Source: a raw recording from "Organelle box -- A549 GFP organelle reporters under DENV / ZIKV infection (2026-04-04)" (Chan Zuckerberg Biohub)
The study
Live A549 human lung adenocarcinoma cells, each well carrying one GFP-tagged organelle marker, were imaged in 3D every 6 h on a spinning-disk confocal, either uninfected or infected with Dengue or Zika virus, so that organelles can be compared across conditions.

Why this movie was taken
It is one field of the uninfected control (well A4) for the PNPLA2 marker; other fields show the same well, or the Dengue (A5) and Zika (A6) wells, with the same layout and fixed contrast. Left: GFP-tagged PNPLA2, a marker for lipid droplets, as the archive's maximum projection, which may not span the whole cell depth; reduced in size, gamma 0.7, brightest parts can saturate. Right: label-free phase, one plane, reconstructed from brightfield. Five frames, at 0, 6, 12, 18 and 24 h after the first; 0.352 µm per pixel. No virus was added to this well; filming began a few hours after virus was added to the infected wells. Cells can move, divide or detach unseen between frames. Bleaching, drift and focus are uncorrected. There is one well per condition, and its fields may overlap, so they are not independent replicates. The field was not chosen for what it shows and may be uneventful.

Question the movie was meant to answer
Without infection, how do the PNPLA2-GFP signal and the cells' number, shape and arrangement look over 24 h, and does anything change?

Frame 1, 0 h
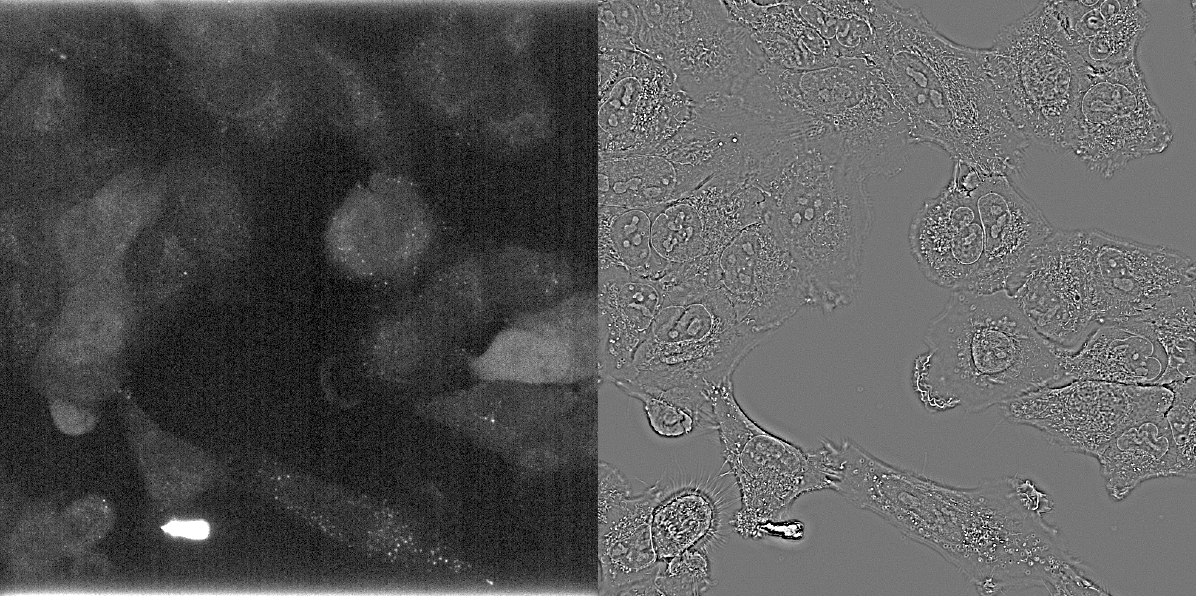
These A549 lung epithelial cells carry GFP on PNPLA2 (also called ATGL), the lipase that takes the first fatty acid off stored triglyceride. From other work, PNPLA2 moves between the cytosol or ER and the lipid droplet surface, where ABHD5 activates it and G0S2 restrains it, and the freed fatty acids feed mitochondria or membrane synthesis. Flaviviruses tap this fat supply, partly by driving lipophagy (PMC8175637), so this virus-free well shows how much droplet signal, growth and movement the cells produce on their own.

At the start, most PNPLA2-GFP is a faint haze through the cell bodies, so only a small part is visibly concentrated on probable droplets. The elongated cell beside the open gap holds the most puncta, dozens along its body, and its densest cluster lies on a patch of refractile granules in phase, as droplets would. A compact cell body with two nuclei carries a smaller set around them; it is either a binucleate cell or two closely joined daughters. Haze brightness varies several-fold between neighbours, probably from differences in expression and cell thickness.

The cells look healthy and subconfluent: spread islands with clear nuclei and nucleoli, and thin margins facing bare substrate, which takes up a little over a quarter of the field. Two margins are folded up into dense crests, probably actin ruffles on cells exploring the gap. A rounder cell is ringed by fine retraction fibres, so it has pulled in its edges, perhaps approaching division. The saturated, refractile body without a visible nucleus is probably a dead-cell remnant or debris, not lipid storage.

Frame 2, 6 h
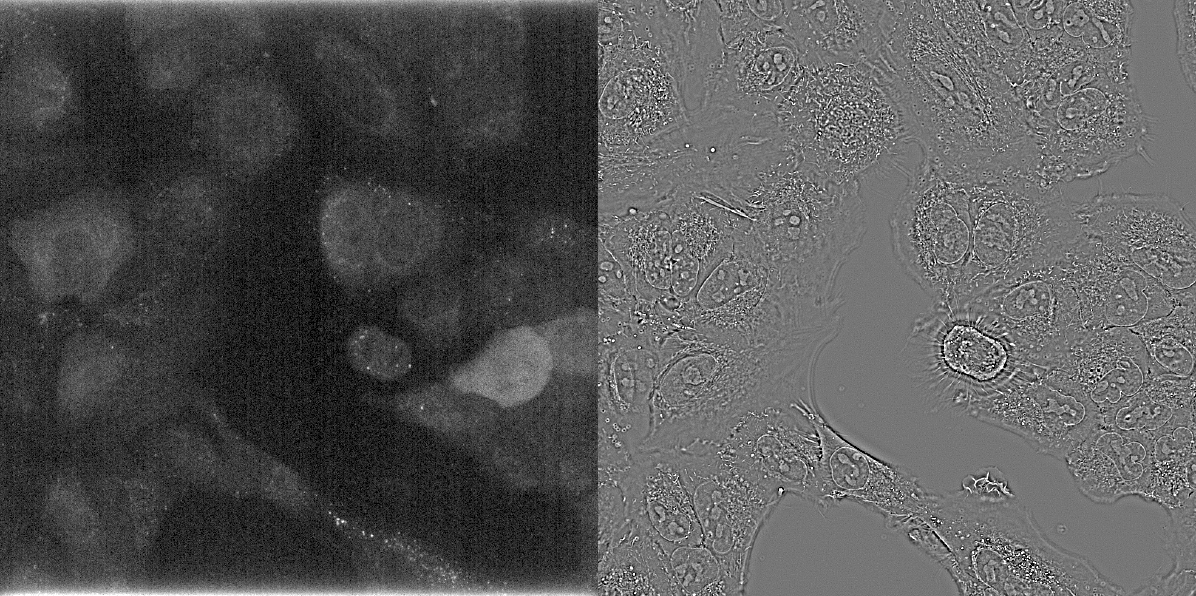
The control cells keep moving, spreading and changing shape, while PNPLA2-GFP stays mostly diffuse, with no field-wide shift onto puncta. On the left side of the gap, the epithelial sheet pushes a thin margin over bare substrate, probably by actin-driven lamellipodial crawling. On the opposite side, a compact cell ringed by retraction fibres now sits about where a flat cell was, probably that same cell pulling in its edges before mitosis; detachment or stress is possible, and no chromosomes are resolved. Its puncta lie mainly near its rim, perhaps droplets crowded outward as it rounded.

Where the earlier rounded cell was, two spread cells now lie side by side. Division and respreading would explain them, but so could re-flattening and migration. The paired nuclei remain together in a broader, flatter cell area, which still fits either binucleation or joined daughters. The elongated cell's puncta persist, now strung along a narrow strip, suggesting that its probable droplet pool lasts for hours. The saturated body is gone, supporting loose debris or a dead remnant.

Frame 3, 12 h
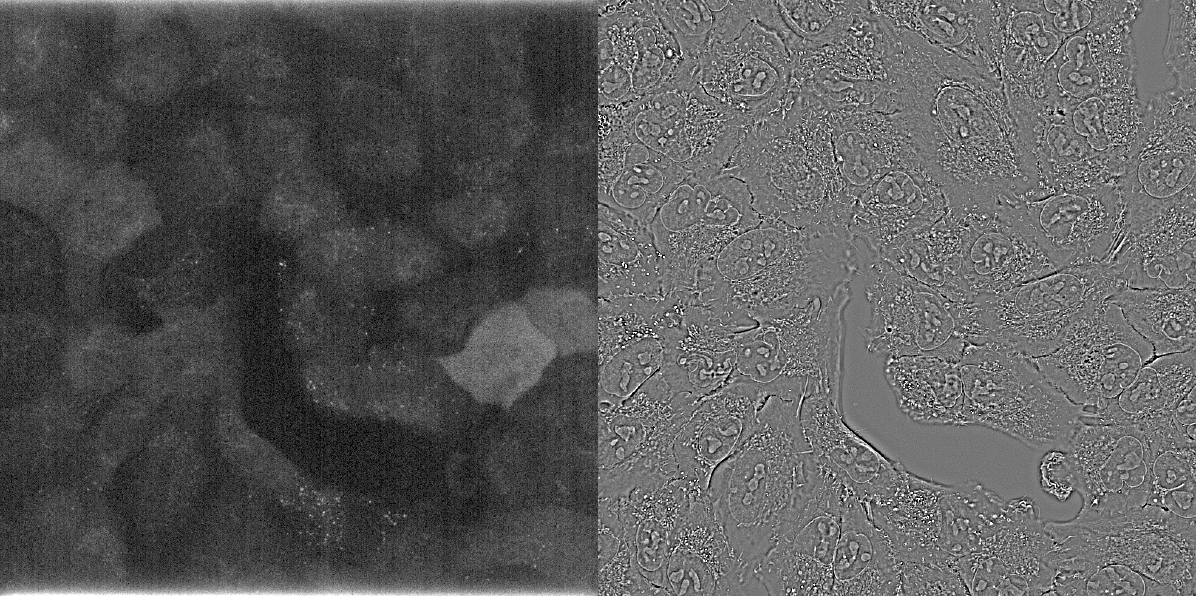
The epithelial sheets are closing the bare substrate: the lower clearing is now covered by cells and the main gap has shrunk to a bent channel, with margins from both sides meeting at its upper end. Bare substrate has dropped from about a fifth of the field to about 3%. Spreading and migration probably do most of this, with division adding cells. The retraction-fibre-ringed cell is gone, and beside its former position two similar cells lie flattened against a shared border. They are probably its daughters, which strengthens the mitotic reading, although mitosis itself fell between frames and neighbours could have moved in.

Both cells of this pair carry PNPLA2-GFP puncta, many toward the gap, as expected if a mother's droplets were shared out. The brightest cell has flattened into a polygon yet stays diffuse, so abundant PNPLA2 does not by itself produce visible puncta, though its strong haze could hide dim ones. The formerly elongated cell's puncta now form a looser patch, probably because the cell has spread. More puncta show along the gap edge, but most cells remain hazy. The refractile crescent at the channel's end sits on a cell's free margin and has no nucleus, so it is probably a membrane ruffle, like the folded crests seen on gap-facing margins at 0 and 6 h; a dying cell or debris is less likely.

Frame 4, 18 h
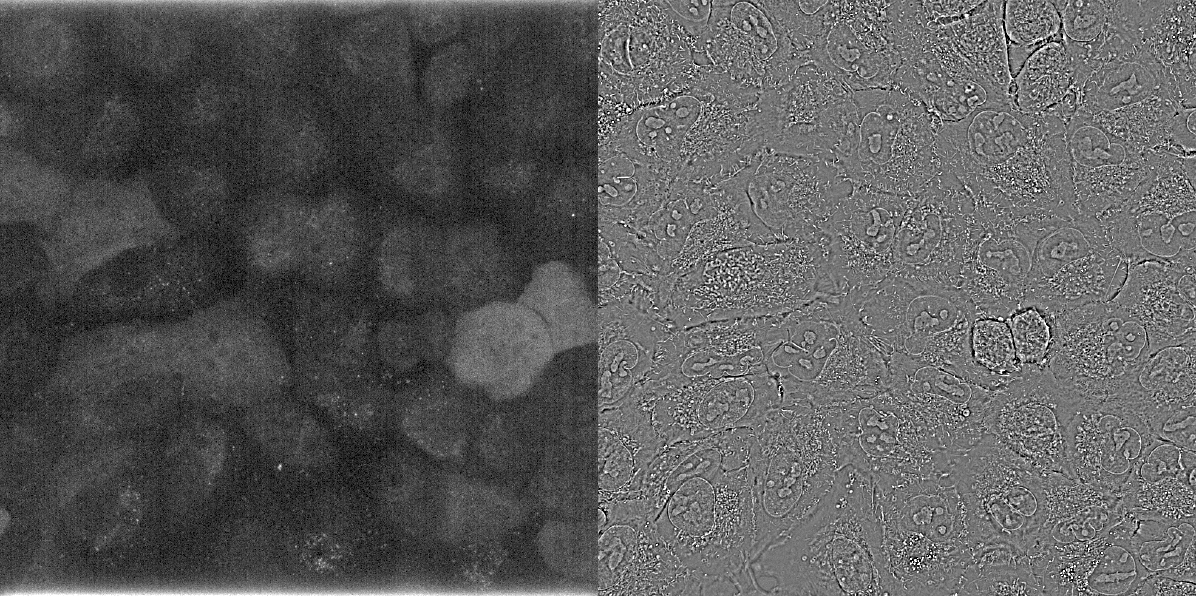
The uninfected cells have closed their sheet. The bent channel and the small clearing near the top are now covered, and cells with clear nuclei meet where bare substrate lay. Migration and spreading probably did most of this, with division contributing: two small, rounded cells now press together beside the brightest cell, most likely new daughters that have not yet flattened. A second compact pair near the top may be the same, though neither division was caught. Cells therefore probably still divide around the time of closure, but these may have committed to mitosis while space remained, so the frame does not show whether confluence slows proliferation.

PNPLA2-GFP remains mostly diffuse. The puncta once lining the gap are sparser there, perhaps because that margin dispersed as cells rearranged; lipolysis or a focus change could also explain it. Elsewhere a few cells hold tight clusters, and the clearest of them match densely granular cytoplasm in phase, supporting lipid droplets. The brightest cell is rounder in outline but flat and still without clear puncta. The crescent-shaped ruffle at the channel's end has gone, as expected once its margin met neighbours and no free edge was left.

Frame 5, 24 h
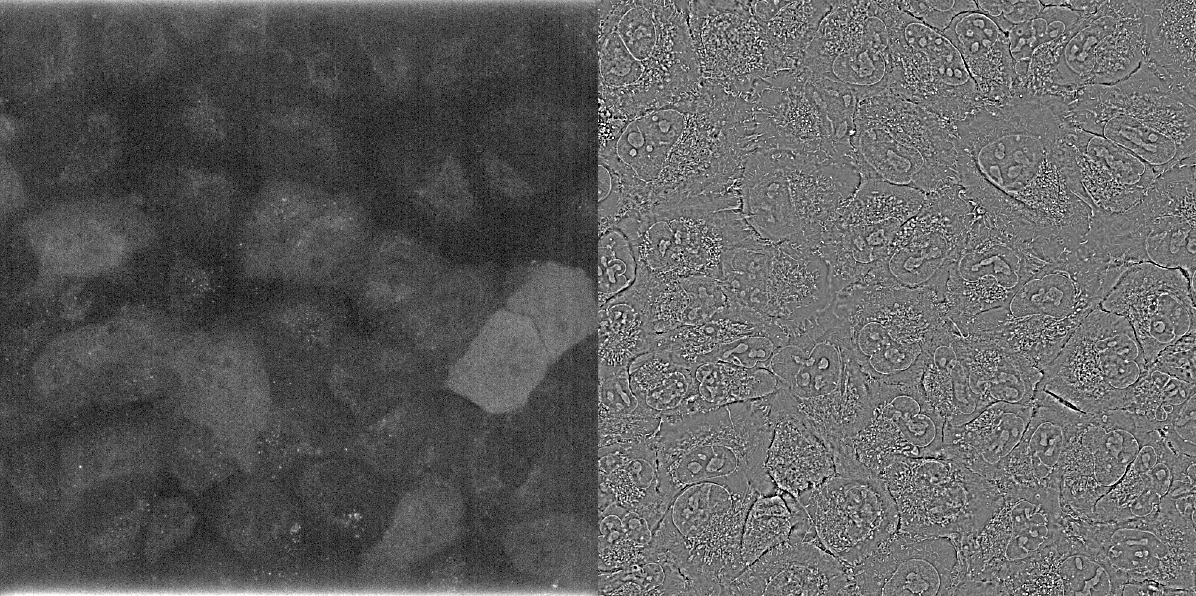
The uninfected cells hold a closed sheet and keep reshaping within it. The rounded pair beside the brightest cell is gone, and two flattened cells with clear nuclei lie close to that spot. They are probably the pair after respreading, which supports reading them as daughters, though neighbours may have shifted in. The compact pair near the top has likewise given way to flattened cells. Near the bottom, two compact, sharp-edged cells of similar size now meet at a corner, without clear nuclei. They resemble the earlier pairs, so they are probably new daughters, which would mean division continued after closure; cells squeezed by their neighbours could look similar.

PNPLA2-GFP stays mostly diffuse. The brightest cell has become angular along a straight border with its bright neighbour, still without clear puncta; its haze covers the nucleus about as brightly as the cytoplasm, with faint gaps at the nucleoli. Where one tight cluster sat near the bottom, two small ones now lie apart; droplets may have been split between daughters, or simply redistributed. Haze across the field is slightly stronger than at 18 h, but the darkest places brightened too and the brightest cell did not, so background or out-of-focus light may explain it.

Over 24 h, then, the cells closed their gaps and probably divided. Distinct puncta did not increase with the cells: their number fell modestly, so per area of cell cover they became about half as dense. That thinning belongs in the baseline for the infected wells.

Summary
PNPLA2 (ATGL) begins breaking down stored triglyceride. From other work, it moves between the cytosol or ER and lipid droplets, and tagged ATGL in hepatoma cells is likewise mostly cytoplasmic with some on droplets (PMC7316345), so haze suggests unconcentrated protein and puncta are probable droplets. Here it stayed mostly diffuse, with puncta in a minority of cells.

At 0 h the A549 cells formed spread islands around bare substrate, some with ruffled margins, and one elongated cell held dozens of puncta. By 6 h margins were advancing into the gap and one cell had rounded up with retraction fibres. At 12 h the gap was a bent channel, and two flattened cells sharing a border, both with puncta, lay beside the rounded cell's former position. They are probably its daughters. By 18 h the sheet had closed, a compact rounded pair suggested another division, and tight puncta clusters matched granular cytoplasm. At 24 h flattened cells lay near that pair's position and a new compact pair had appeared near the bottom. Crawling and spreading, probably helped by division, filled the space while puncta were locally rearranged and thinned out.

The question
The movie answers this partly. Cell arrangement is clear: bare substrate falls from about 28% of the field (0 h) to 19% (6 h), 3% (12 h) and none (18 and 24 h). Shapes change from spread or elongated to packed and polygonal. Visible nuclei rise from roughly 30 to nearly 60 by eye, but division and immigration cannot be separated, and no mitotic figure was clearly resolved.

PNPLA2-GFP shows no field-wide shift onto puncta. Distinct puncta fall modestly in number while cells cover more area, so their density per cell area drops by about half; the three other fields of this well examined also thin out. Cell growth and division without new droplet signal could dilute them, but lipolysis, changes in focus or the limited projection depth could too. Haze rises slightly at 24 h while the brightest cell does not, so a background change is as likely as more protein. There is no sign of strong bleaching. This is one well, and its fields may overlap.

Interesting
1. Abundant PNPLA2 does not ensure visible puncta: the brightest cell stays diffuse in every frame. Its haze can hide dim spots, since test spots found reliably in dim cells are often missed there, but bright clusters should show. Its signal also covers the nucleus, with gaps at nucleoli. It may have few droplets, saturated binding sites, or a tagged fragment that no longer binds them; GFP-tagged truncations of the related PNPLA5 lacking the droplet-targeting region stay in cytoplasm or nucleus (PMC3669214). The projection may also overlay cytoplasm on the nucleus. The observation is firm, the cause unknown. Droplet dye with oleate loading, single z-planes and an anti-GFP blot would separate these.

2. In this field puncta are several-fold denser within about 28 µm of open substrate than deeper in the sheet at 0 to 12 h. Another field of the same well shows the reverse, so the pattern more likely reflects a few droplet-rich cells, such as the elongated one, than an effect of free edges. Confidence in an edge effect is very low. Dye-stained droplets could be counted at several plating densities and in a wound assay with tracked cells.

3. Many cells have dense cytoplasmic granules in phase, especially at 24 h, with few matching PNPLA2 puncta, although the clearest puncta clusters do lie on such granules. The rest could be droplets lacking detectable PNPLA2, lysosomes, mitochondria or lamellar bodies, which A549 cells can make. The mismatch is moderately certain, since the phase plane and projection differ. Co-imaging droplet dye, LysoTracker and ABCA3 in matched z-planes would separate these.

